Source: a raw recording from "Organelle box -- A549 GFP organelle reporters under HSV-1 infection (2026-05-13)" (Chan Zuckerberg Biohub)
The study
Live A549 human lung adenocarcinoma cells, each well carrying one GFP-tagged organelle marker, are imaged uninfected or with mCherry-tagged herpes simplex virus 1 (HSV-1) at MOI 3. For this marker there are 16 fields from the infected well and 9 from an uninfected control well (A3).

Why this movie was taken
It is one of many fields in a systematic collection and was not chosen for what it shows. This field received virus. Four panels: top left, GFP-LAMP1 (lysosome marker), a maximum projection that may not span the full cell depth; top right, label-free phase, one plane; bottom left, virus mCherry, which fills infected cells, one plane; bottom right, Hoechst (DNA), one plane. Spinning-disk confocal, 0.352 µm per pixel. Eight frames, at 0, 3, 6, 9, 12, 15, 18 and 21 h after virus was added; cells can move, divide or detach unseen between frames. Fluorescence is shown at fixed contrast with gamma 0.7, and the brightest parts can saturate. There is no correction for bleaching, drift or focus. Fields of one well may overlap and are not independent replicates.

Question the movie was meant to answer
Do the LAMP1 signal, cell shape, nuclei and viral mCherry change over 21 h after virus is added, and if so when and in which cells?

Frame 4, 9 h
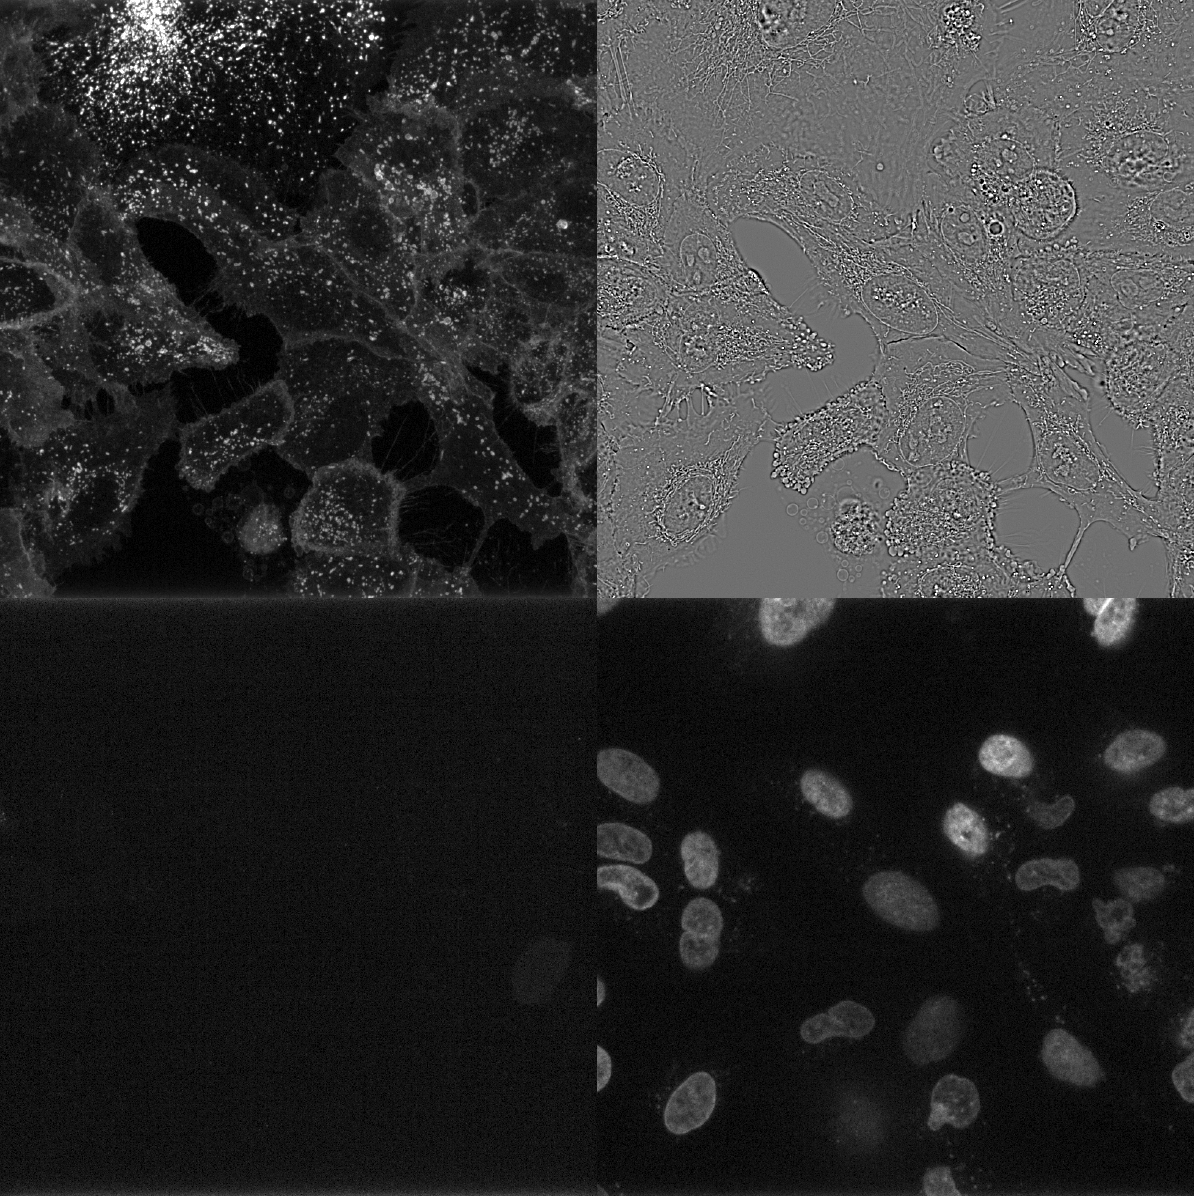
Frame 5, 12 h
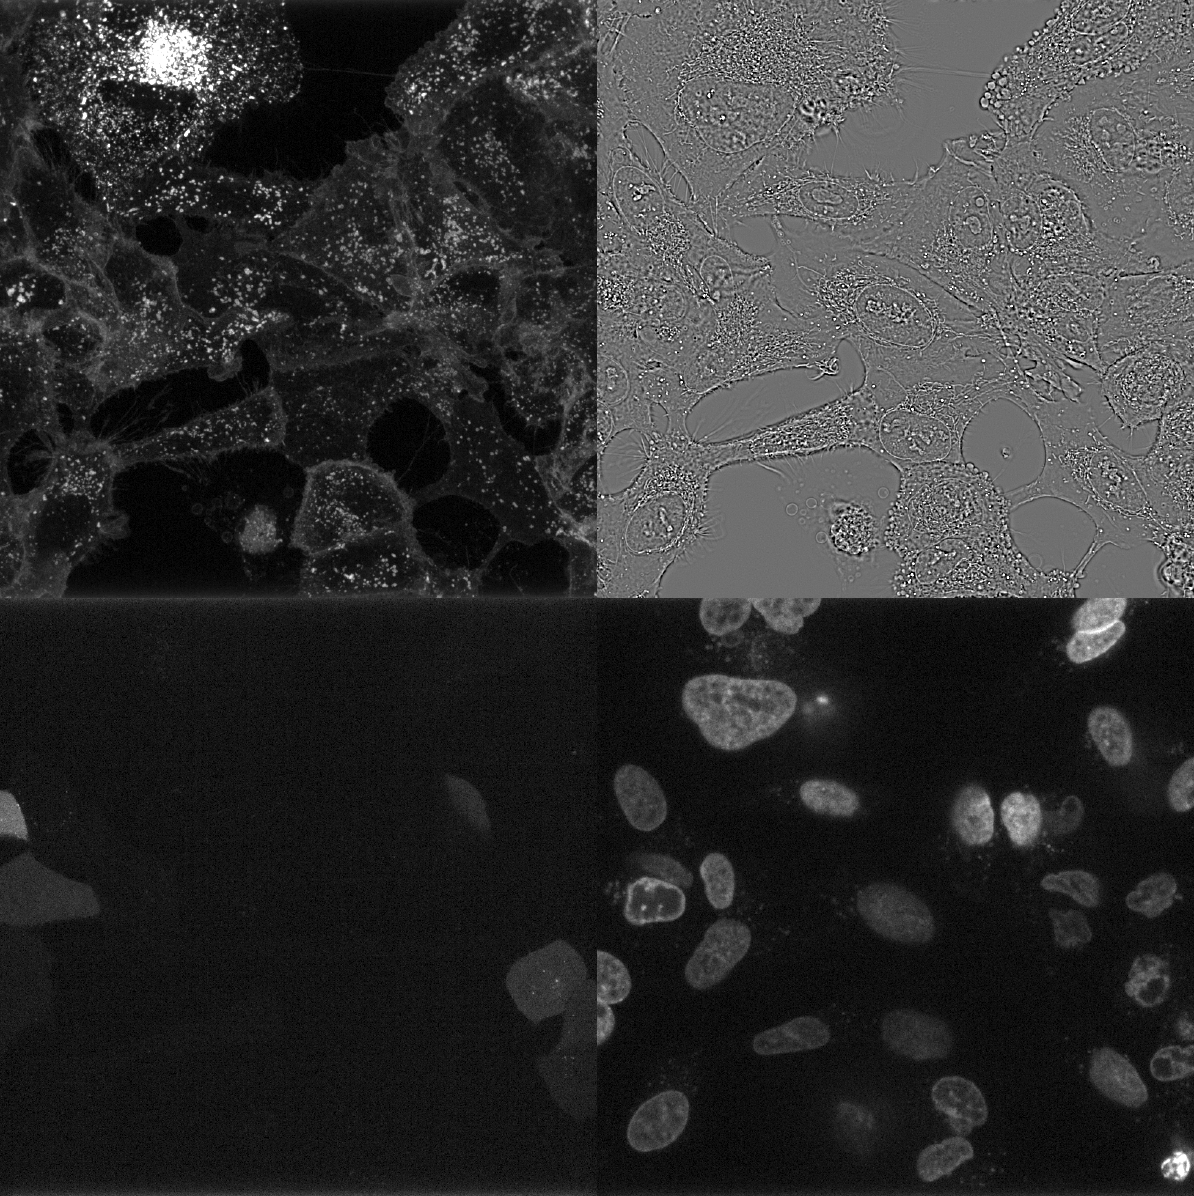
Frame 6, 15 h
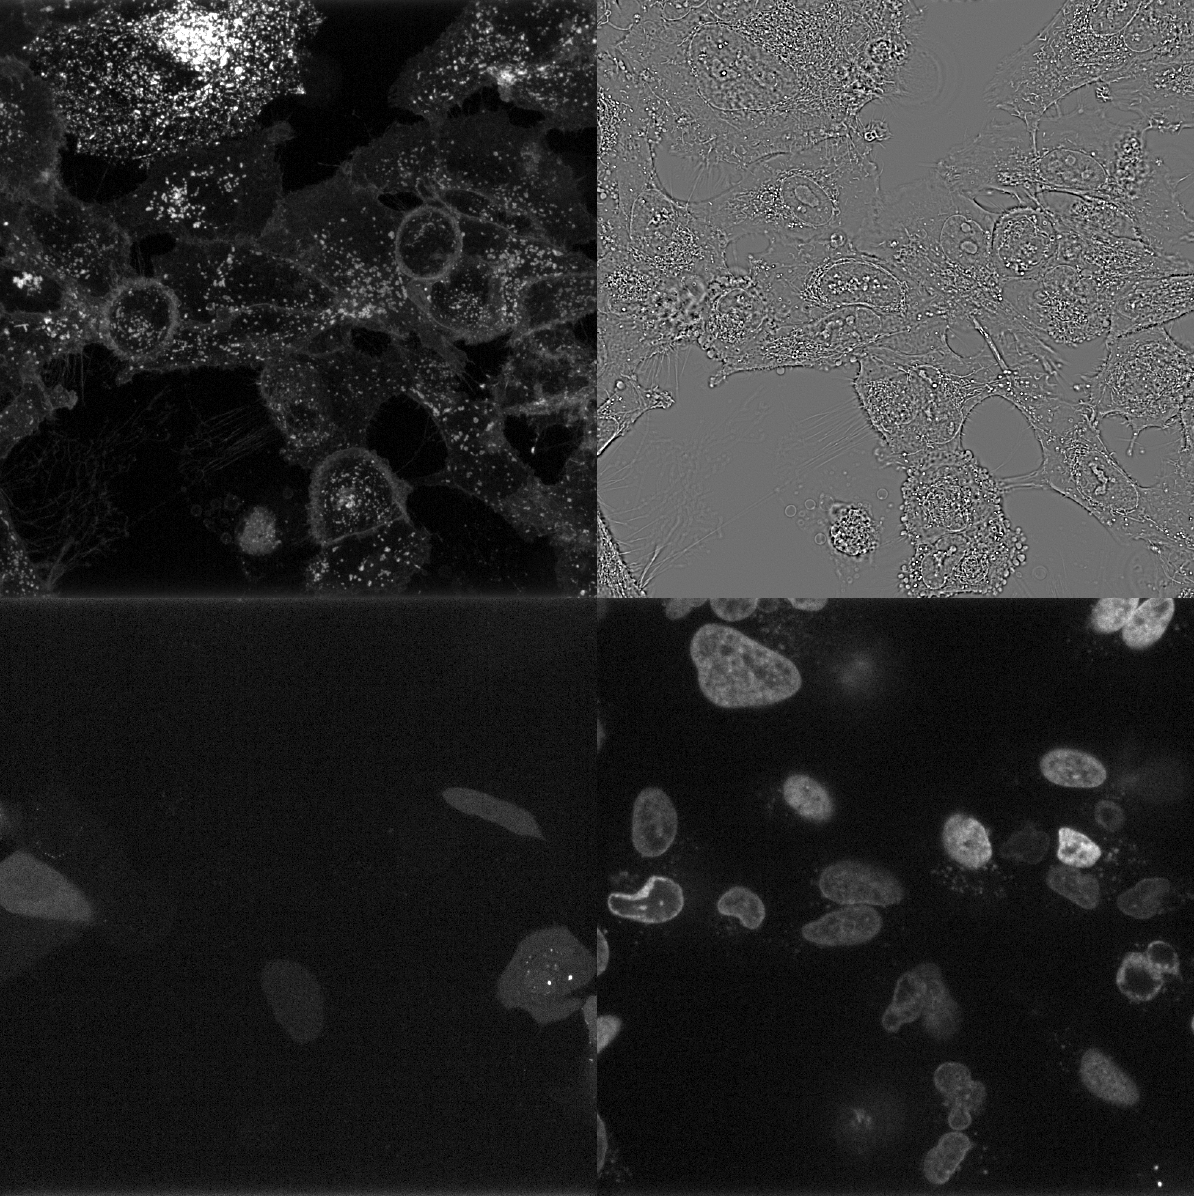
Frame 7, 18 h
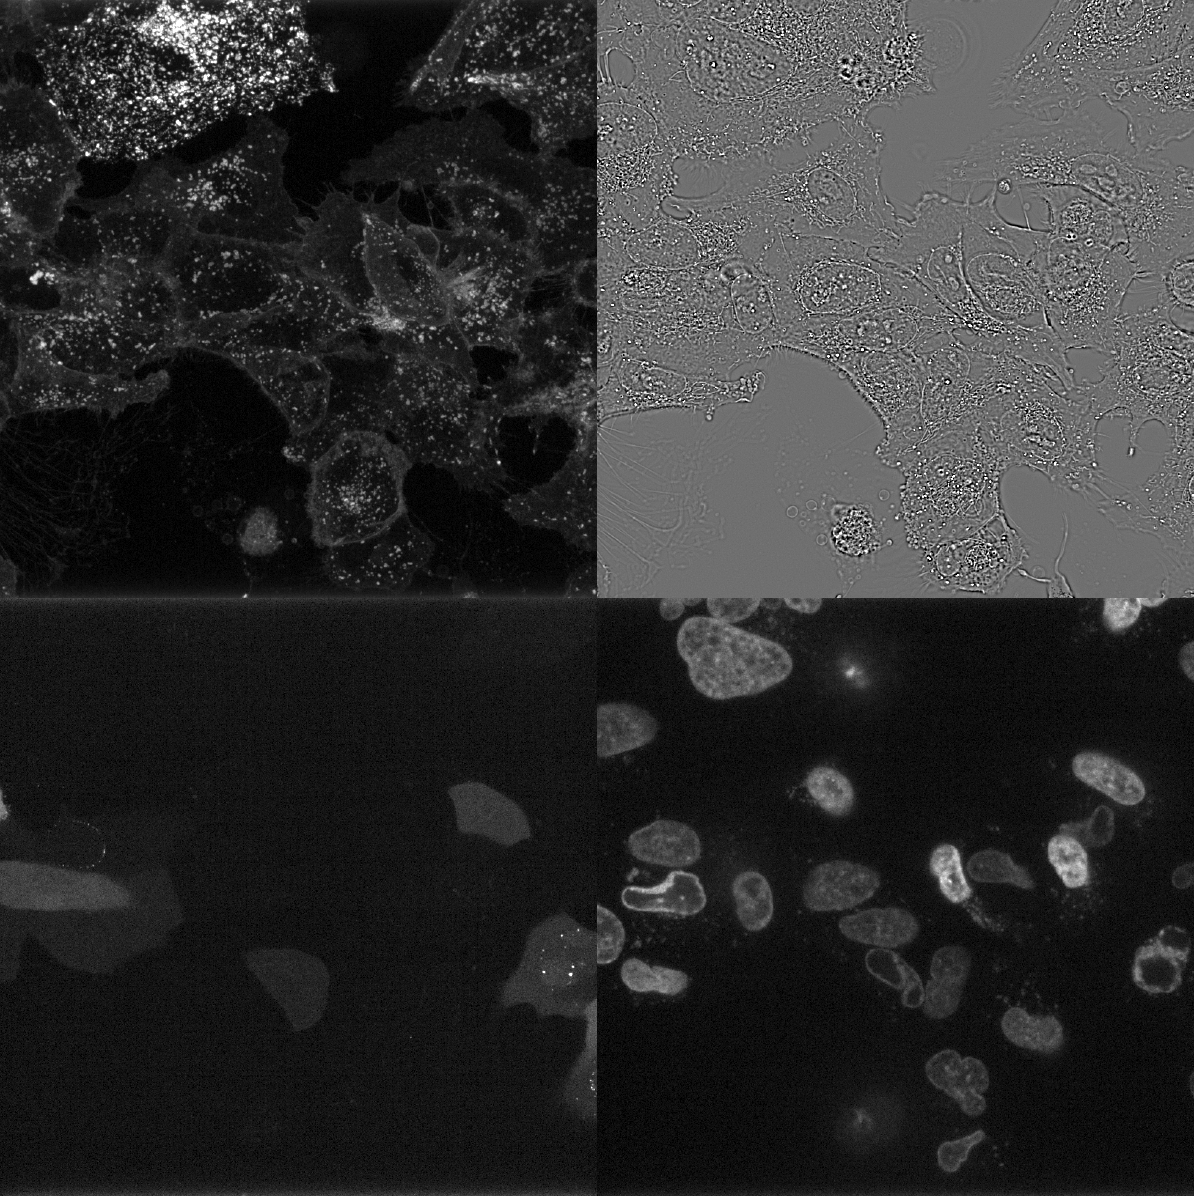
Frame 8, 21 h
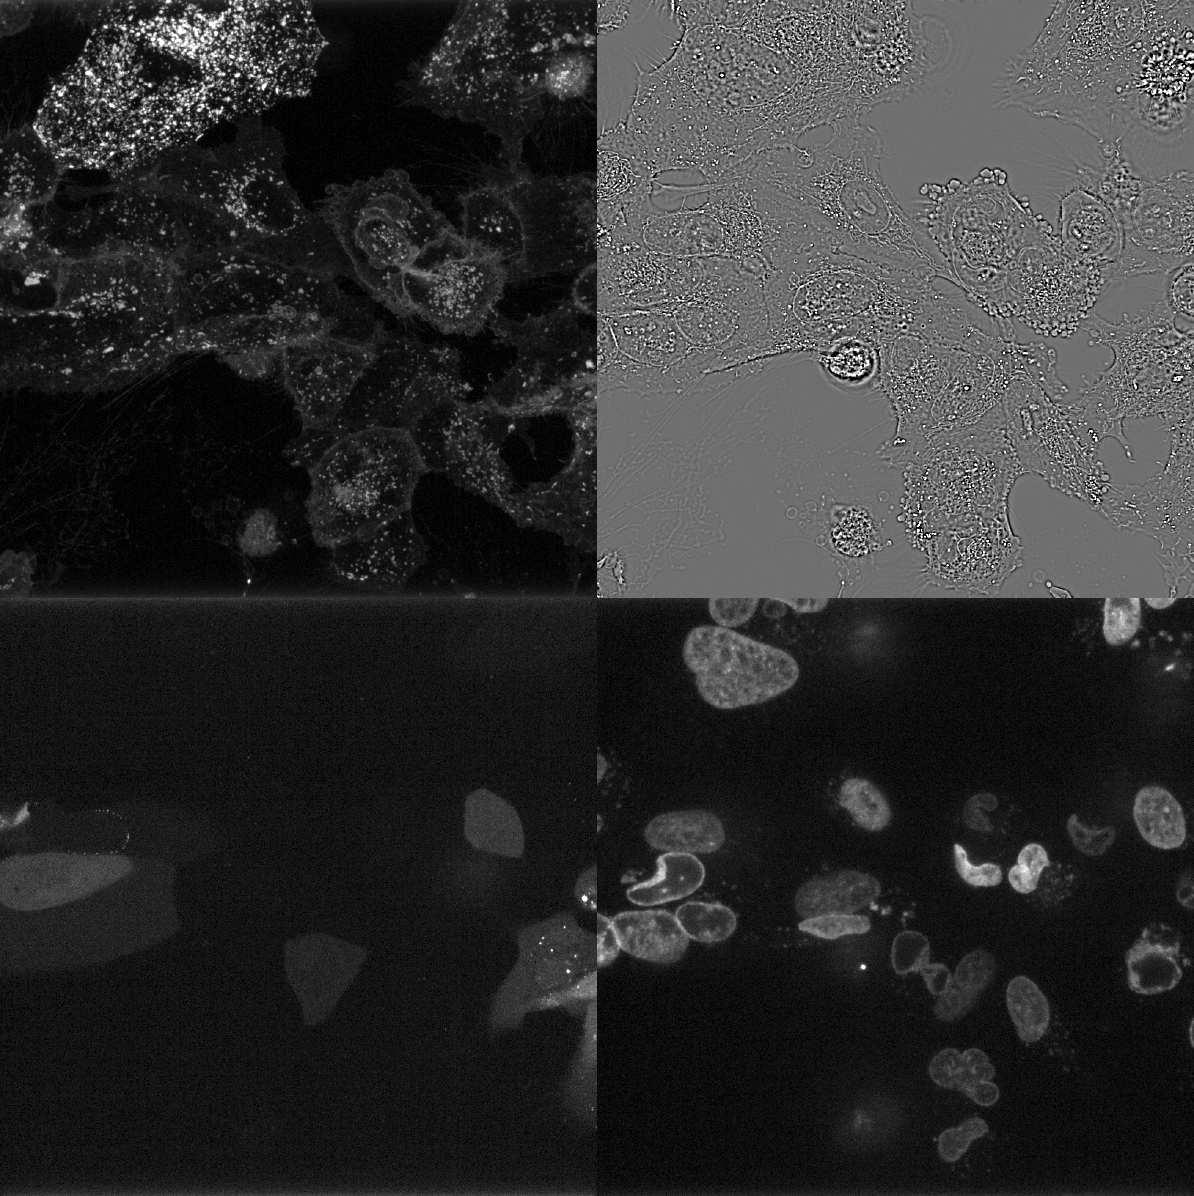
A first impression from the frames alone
Arc of mCherry puncta stays with one nuclear rim for at least 9 h. Seen: tiny mCherry puncta border part of a smooth nucleus at 12 h, persist at 15 h, brighten by 18 h and move with the nucleus at 21 h, while diffuse mCherry in that cell stays weak. Known: HSV-1 capsids dock at nuclear pores, and new capsids leave through the nuclear envelope. Inference: these could be capsids held at the envelope in a stalled infection, assembly or egress sites, or reporter aggregates near the centrosome. The one-sided distribution and long persistence in a dim cell do not fit ordinary cytosolic filling.

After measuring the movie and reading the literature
Beads of viral reporter outline one nucleus
In one weakly infected cell out of four infected fields examined, tiny dots of the red viral reporter lie along the edge of the nucleus from 12 to 21 hours after virus was added and a few grow brighter, but this movie cannot show whether they are virus particles or clumps of the reporter.

What the dots are is untested: the mCherry-carrying protein is not named, there is no capsid or pore stain, and mCherry is one plane. That the dots exist and sit on the nuclear edge is firm, for one cell.

In this cell, 10, 10, 16 and 15 mCherry dots lie on the Hoechst outline at 12, 15, 18 and 21 h, with 0, 1, 0 and 1 elsewhere nearby, where 2–4 rim dots would be expected by chance. At 9 h there is one weak dot. A few dots brighten greatly. The nucleus turns by about 90° between 15 and 18 h and the dots remain on its outline, but single dots cannot be followed across 3 h gaps.

The first reader's picture needs two corrections. The dots cover about half the outline by 18 h, so this is not a centrosomal clump. And the cell's diffuse reporter rises, from −2 at 9 h to 15, 26, 38 and 44, so infection is slow, not shown to be stalled.

The pattern was found in one cell. Three other infected fields and two control fields contain none. Using a threshold set at the uninfected 99th percentile, 0 of 33 dim positive nucleus-frames in the three other infected fields has three or more rim dots. In a looser set, 86% of artificial rim dots were recovered. The screen cannot judge brightly filled cells, and fields of one well are not independent.

My preferred reading is viral particles at the envelope, 45%, perhaps a second wave from the very bright cell touching this one at 12 h. Incoming capsids at a neighbouring nucleus are already published (PMC3432071), as are late capsids at pores in pUL16/pUL21 mutants but not wild type (PMC10718459). Several results cut against it. None of 58 dim nucleus-frames close to a bright cell in the other infected fields shows the pattern. Filled nuclei look mostly even and the record says mCherry fills cells, unlike a capsid tag. The tendency of dots to face granular cytoplasm is not significant (p = 0.07). Reporter aggregates at the envelope remain close behind at 35%; lysosomes or debris 15%, since GFP at the dots is slightly above the rest of the rim at 18–21 h.

Could processing have made it? mCherry is a single plane, so projection did not build the ring; gamma exaggerates faint signal but cannot place dots on a rim in four frames. A single plane can make a surface distribution look like a ring, and the LAMP1 comparison uses a projection. What is new is small: live persistence for 9 h, in one cell.

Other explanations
1. Reporter or reporter-fusion aggregates, or pockets at the envelope (pores, blebs): about 35%. For: dots appear and brighten as diffuse mCherry rises; a cell-filling reporter; large mCherry puncta in another cell of this field. Against: cells with far more mCherry lack beaded rims.
2. Nascent capsids or primary virions in egress: about 12%, inside the 45%. For: 12–21 h timing. Against: no margination, no interior dots, weak reporter.
3. Particles from the original inoculum held in a stalled infection: about 8%, inside the 45%. Against: almost no rim dots at 9 h, though dots below detection then cannot be excluded.
4. Lysosomes, debris or autofluorescence: about 15%. For: GFP at the dots is slightly above the rest of the rim at 18–21 h; debris from the dying neighbour is close. Against: restricted to the nuclear outline; no control nucleus has five or more rim dots (one had 4 at 0 h, with 5 more in its cytoplasm).
5. Single centrosomal aggregate: about 2%; dots span about half the outline.
6. Noise or display artefact: under 1%. The remaining few per cent is unknown.

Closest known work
Nearest: PMC3432071 (opened by passages): HSV-1 GFP-VP26 particles spread from transfected to neighbouring cells and were transported to the neighbouring nucleus; the caption describes 'incoming capsids at the nuclear rim of a neighboring cell' (Fig 3Ei). Same: fluorescent dots at a nuclear rim beside a producer cell. Differs: known capsid tag, fixed cells. New here: only the live 9 h persistence in one cell with an unidentified reporter.
PMC10718459 (opened by passages): HSV-2 mCherry-VP26, and HSV-1 capsids by VP5 staining, lie at the nuclear envelope at 18 h without pUL16 or pUL21, not in wild type. Same: late rim puncta. Differs: mutants, fixed cells, capsid and pore markers.
PMC8673650 (abstract only): capsids tracked relative to marginated chromatin; no margination here.
PMC8065994 (abstract only): incoming KSHV capsids docked at pores; different virus.
PMC5958057 (abstract only): MxB restricts herpesviruses; not tested here.

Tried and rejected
First screen counted noise in saturated cells as rim puncta; replaced by one limited to dim surroundings, which therefore cannot see rims inside bright cells. A check gave no output. Outlines at 18–21 h merged two nuclei and were recut. My first weak-positive threshold also admitted control nuclei, 31 nucleus-frames in the two opened controls, so the '114 weak-positive' count was withdrawn and replaced with control-calibrated counts. The bright right-hand cell was rejected as a second case: rim puncta 0/3, 4/9, 4/12, 6/14 for a rim area of 23–32%. Candidates in other fields were outlines or diffuse clusters. LAMP1 direction was contaminated by neighbours and inconclusive; the granular-side association was not significant. Neighbour contact as cause found no support in other fields. A folder other7 that I did not open has no mCherry and is not counted.

